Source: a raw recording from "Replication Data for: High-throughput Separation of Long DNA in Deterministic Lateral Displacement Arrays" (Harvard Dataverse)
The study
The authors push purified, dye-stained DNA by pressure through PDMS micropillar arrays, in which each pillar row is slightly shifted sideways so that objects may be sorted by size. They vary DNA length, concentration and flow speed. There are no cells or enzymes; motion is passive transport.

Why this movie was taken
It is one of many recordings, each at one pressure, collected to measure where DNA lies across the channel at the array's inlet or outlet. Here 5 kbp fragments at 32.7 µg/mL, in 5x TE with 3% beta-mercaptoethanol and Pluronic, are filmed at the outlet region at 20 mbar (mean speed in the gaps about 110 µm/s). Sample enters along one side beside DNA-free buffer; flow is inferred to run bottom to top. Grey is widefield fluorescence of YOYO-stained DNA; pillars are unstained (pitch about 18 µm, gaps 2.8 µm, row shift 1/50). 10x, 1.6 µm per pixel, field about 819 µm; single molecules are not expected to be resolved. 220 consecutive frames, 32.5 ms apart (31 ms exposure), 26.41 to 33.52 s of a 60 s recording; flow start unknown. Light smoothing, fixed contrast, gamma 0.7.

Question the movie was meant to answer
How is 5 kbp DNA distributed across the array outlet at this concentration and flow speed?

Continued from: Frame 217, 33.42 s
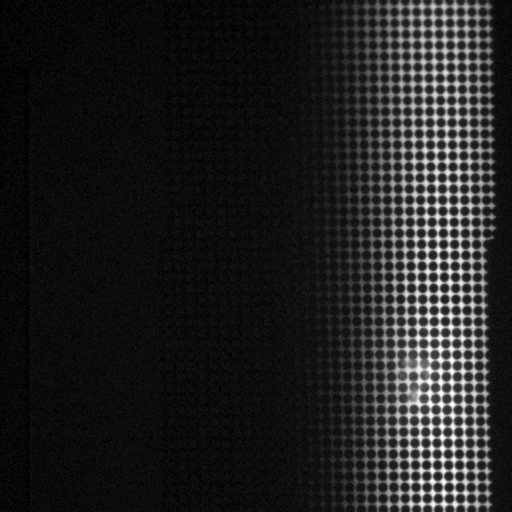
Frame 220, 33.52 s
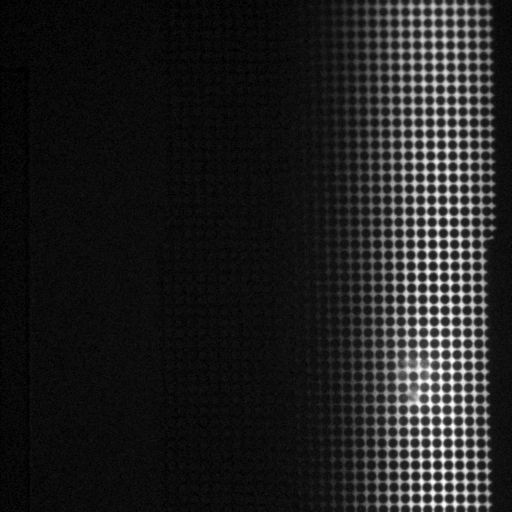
The DNA keeps its steady outlet distribution to the end of the clip. In 0.10 s, DNA in the faster fluid should advance only about 10 µm, half a row, and diffuse less than 1 µm sideways, too short an interval to show the flow by itself.

The steadiness of the profile alone would not prove renewal: over 7.1 s, coils in stopped fluid diffusing at 2–3 µm²/s would spread only about 6 µm, a third of one column, hardly visible in a fade about 125 µm wide. The proof is in the fluctuations, which moved downstream at about 100 µm/s throughout the preceding seconds while the averages stayed level. The clip therefore establishes a flowing, balanced supply and the outlet profile itself: one wall-side stream with a broad edge, a dip beside the wall and no separated band. How it formed remains an inference.

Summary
In this sorting device, pressure carries YOYO-stained 5 kbp DNA coils between PDMS pillars. Coils above a critical size, about 0.6 µm by the rigid-sphere formula, should be bumped along the tilted pillar lines, while smaller ones should follow the fluid. A 5 kbp coil is probably 0.4–0.5 µm across, and at this slow flow it should diffuse farther per row than the 0.36 µm row shift.

From 26.41 to 33.52 s the DNA kept one steady distribution: a wall-side stream, densest about 80 µm from the wall, fading over about 125 µm toward buffer. Through this fixed profile the DNA visibly flowed. Small density fluctuations, about 2% in the core, passed from space to space at about 100 µm/s in the inferred direction, bottom to top, so supply and loss were balanced. They probably mark the faster fluid; the average over all fluid is estimated at 40 µm/s. No bands, waves or moving clumps appeared, and the patch over the pillars stayed fixed. The profile was probably set upstream, by diffusion combined with partial bumping away from the wall.

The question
At the outlet, 5 kbp DNA at 32.7 µg/mL and 20 mbar lies in a single stream filling roughly the wall-side third of the array (half of peak signal at about 160 µm from the wall), with a broad graded edge, a dip beside the wall, a thin tail to about 320 µm and no second band. The movie answers the distribution question clearly for these seconds; out-of-focus light and uneven illumination still limit the numbers. Displacement is supported but not measured: the flow direction is now seen, and the stream's edge lies about 100 µm farther from the wall than at 500 mbar, but the inlet profile is missing. Stability over longer times is untested.

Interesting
First, the wall-side column has only about 60% of the peak DNA signal. At 500 mbar in the same field it is among the brightest, so illumination is excluded, and viscous flow alone should not depend on speed. Weak bumping that acts when coils diffuse between rows is the likeliest cause, with moderate confidence. Inlet profiles and longer or shorter DNA would test it.

Second, a fixed patch of signal crosses several pillars. It keeps its relative brightness at 10 and 50 mbar, goes dark at 500 mbar where the stream no longer reaches it, and its signal fluctuates as the stream does. It is therefore very probably sample over poorly bonded or low pillars rather than stuck DNA. Confocal sections would show the fault.

Third, the DNA shows no density waves, which concentrated long DNA can form in similar arrays when driven fast [PMC10893274]. The visible fluctuations grow toward the thin side as chance variation in coil number would. At tenfold concentration and the same pressure they are smaller still, under 1% in the core, so concentration alone does not bring waves at this speed. Raising length and speed separately would show which one does.

